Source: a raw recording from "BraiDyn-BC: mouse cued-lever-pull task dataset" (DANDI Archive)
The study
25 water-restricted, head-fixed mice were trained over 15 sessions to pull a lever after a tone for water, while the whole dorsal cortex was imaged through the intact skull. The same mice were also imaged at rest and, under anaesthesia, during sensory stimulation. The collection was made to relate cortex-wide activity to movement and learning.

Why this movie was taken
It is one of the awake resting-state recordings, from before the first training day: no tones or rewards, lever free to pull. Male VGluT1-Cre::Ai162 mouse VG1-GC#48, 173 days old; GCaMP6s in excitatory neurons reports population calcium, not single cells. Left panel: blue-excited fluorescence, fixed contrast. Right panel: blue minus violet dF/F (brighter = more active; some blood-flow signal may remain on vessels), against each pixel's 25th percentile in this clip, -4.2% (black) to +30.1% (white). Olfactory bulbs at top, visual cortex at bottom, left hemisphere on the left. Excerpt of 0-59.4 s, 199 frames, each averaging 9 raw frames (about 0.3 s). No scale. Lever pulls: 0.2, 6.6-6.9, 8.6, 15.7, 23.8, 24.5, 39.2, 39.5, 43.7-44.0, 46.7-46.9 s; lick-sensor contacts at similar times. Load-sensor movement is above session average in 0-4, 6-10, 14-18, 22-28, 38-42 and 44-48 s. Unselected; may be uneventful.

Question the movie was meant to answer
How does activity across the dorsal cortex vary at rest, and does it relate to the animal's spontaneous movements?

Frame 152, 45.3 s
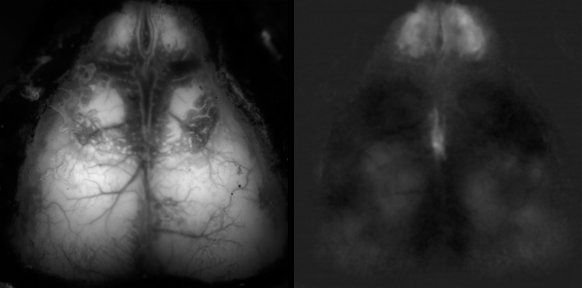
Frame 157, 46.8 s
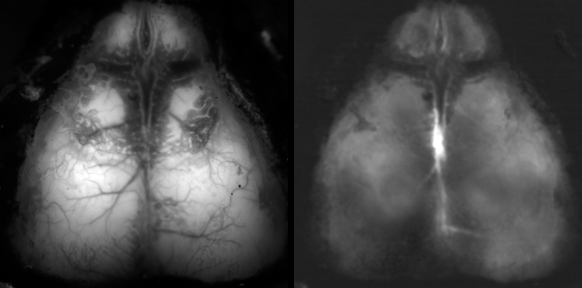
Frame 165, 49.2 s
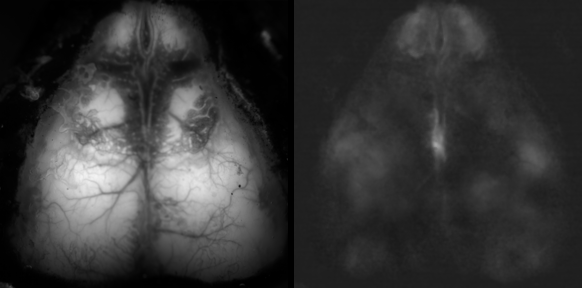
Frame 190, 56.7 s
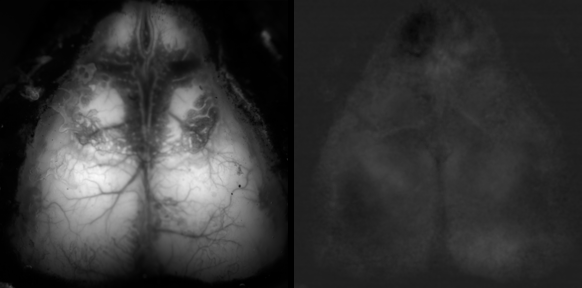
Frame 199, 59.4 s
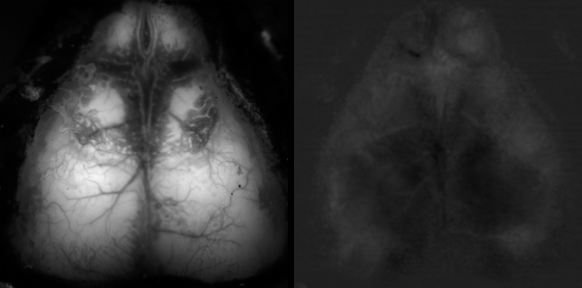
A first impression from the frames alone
A selective medial plus far-lateral network switches on with the olfactory bulbs while central somatosensory cortex dips. Seen: at 57.6 s two medial strips that splay apart toward the front, two compact far-lateral posterior patches and the bulbs brighten together, while central cortex is below baseline on both sides. No pull or above-average movement is recorded. The medial strips are already faintly raised at 55.8 s, and the central dip is still present at 59.4 s, after the strips have faded. The map differs from every pull-related wave in the clip, in which central sensorimotor cortex is strongly recruited. Established: midline and lateral association areas of mouse cortex can co-fluctuate at rest, sometimes opposite to somatomotor areas. Inference: this may be a brief default-mode-like or orienting state, for example after an unrecorded sound or at a small arousal shift, with the lateral patches being auditory or temporal association cortex. The joint bulb activation is the least expected part.

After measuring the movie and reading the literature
Midline and rear-side cortex briefly brighten at rest
Once in a minute-long clip of a still, awake mouse, strips beside the brain's midline and patches at its rear sides lit up for about a second while touch cortex fell; the smell centres brightened too, but across six clips they rose with looser versions of this pattern no more often than chance.

What cannot be tested comes first: there is no pupil, face, breathing or sound trace here, so the cause of this event is unknown. The one test of its most unusual element, a link between olfactory bulbs and cortex, came out at chance: over 32 loose versions of the cortical pattern in six movies the bulbs rose in 13, against 12.4 expected.

What is seen is real. Once, in 1 of 6 movies, with no lever pull and a quiet load sensor, a mirror-symmetric map appears for about a second: two strips beside the midline and two compact patches at the rear sides brighten, the bulbs brighten, and central somatosensory cortex falls. At frame 193 the patches are up about 7%, anterior strips 3-4%, posterior midline about 2%, bulbs 8-10%, and somatosensory cortex is down 2-3%. Uncorrected blue fluorescence shows the same map, and the implied violet change is small in the patches and anterior strips, so this is mainly calcium. Part of the left dip and more of the later darkening comes from the violet subtraction. The baseline choice cannot create it; 0.3 s averaging hides finer order.

Several measurements limit the reading. The bulbs climb gradually from frame 189 while the patches jump at 192, but the early climb is matched in 6% of quiet windows and its onset leads by one frame, so no lead is claimed. The dip is mostly a fall from a small preceding wave. At 51.3-51.6 s strips and patches rise with visual cortex while bulbs and somatosensory cortex stay roughly flat, and the midline rises at 55.5-55.8 s with the bulbs low. Of three bulb rises in low-movement periods, one brought the pattern.

The patches may be auditory cortex: tones gave a weak local response there in the same mouse ten days later, but not on day 15, and the full tone map does not match. A sound is possible and untested. No close copy appears in five other movies.

The best account is an ordinary resting fluctuation of midline and lateral cortex against somatosensory cortex, with a coincident bulb rise; one alerting or sniffing event behind both is the main rival. The nearest known result is the source paper's own statement that bulb, retrosplenial, secondary auditory and visual areas follow pupil dilation in a task session. Voltage imaging reports the same signs under arousal. What is left as new is a single resting instance, worth a check against the dataset's pupil and face videos and no more.

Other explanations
1. One alerting or sniffing event driving both bulbs and cortex, about 30%. For: close timing here; published arousal effects have the same signs (auditory and visual up, barrel down); the source paper links these areas and the bulb to the pupil. Against: coupling at chance over 32 events, bulb lead weak, bulb rise at 32.4 s without medial or lateral rise and at 10.8 s with only weak non-selective rises. Pupil, face and breathing not testable here.
2. Response to an unrecorded sound, about 12%. For: abrupt one-frame lateral jump; tones gave a local response at these sites in the same mouse on day 6 (p=0.019 left, 0.014 right, nine tones, uncorrected). Against: not seen on day 15 in the same mouse (five tones, p 0.76, 0.88), nor in another mouse (four tones, p 0.28, 0.80); the day-6 tone map does not match the whole template (r=-0.04, p=0.57). Audio not testable here.
3. Default-mode-like state, about 5%. For: midline and lateral areas against somatosensory cortex. Against: about 1 s long, one event, no network test possible in one minute.
4. Blood-flow or processing artefact for the whole map, about 3%. Against: raw blue shows it; violet change in the lateral patches and anterior strips is small. It does explain part of the left dip and of the later darkening.

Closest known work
Nearest: PMC12307678 (source, opened in passages): bulb, retrosplenial, secondary auditory and visual areas track the pupil in one task session. Same areas; differs in being pull-aligned, no rest event, no S1 fall.
PMC5883328 (opened in passages): voltage imaging; arousal depolarises then hyperpolarises V1 and auditory cortex, only hyperpolarises barrel cortex. Same signs; differs in no bulbs and, in passages read, no midline areas; mostly running.
PMC13326863 (opened in passages): spontaneous and sound-triggered whisker twitches modulate some auditory-cortex neurons. A candidate cause; auditory cortex only.
PMC11116703 (opened in passages): retrosplenial components of widefield activity, strongest in deep anaesthesia. Same midline unit; different state.
PMC7378796 (opened in passages): bulb neurons lock to sniffing without odour. Bulb reading only.
PMC4458613 (not opened, search listing only): visual responses in retrosplenial area.
Left as new: one instance of this map at rest with S1 falling. The bulb link is not supported by the counts.

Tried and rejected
Bulb lead of 0.6-0.9 s as a finding: withdrawn. The 25% onset lead is 0.3 s in this event; across the 10 bulb peaks checked the sign varies and several pairings are with an earlier wave and not interpretable.
Bulb coupling: at chance, 13 of 32 against 12.4 expected; falls of more than 0.5% in 14 of 32.
Whole-map vascular artefact and camera noise: rejected.
Tone response as a stand-in for sound: local in 1 of 3 task movies; whole map matched in 0 of 3.
Template search: other movies at most r 0.56-0.71 at full resolution. On a coarser grid, frame 193 ranks at the 22nd-66th percentile of main-movie frame templates in other movies and the 15th within its own movie, so it is less repeated than typical at home.
Region rule: recovers frame 193, so it can detect the visible case; its 40.8 s main hit is in a movement period.
Could raw-data handling produce it? The 25th-percentile baseline sets only an offset, and frame differences and raw blue show the map. Averaging 9 raw frames hides any order finer than 0.3 s, violet subtraction deepens part of the dip, and the excerpt ends 1.5 s after the peak, so aftermath and the rest of the session are unseen.
Not possible here: measured violet channel, pupil, face video, audio, atlas registration.

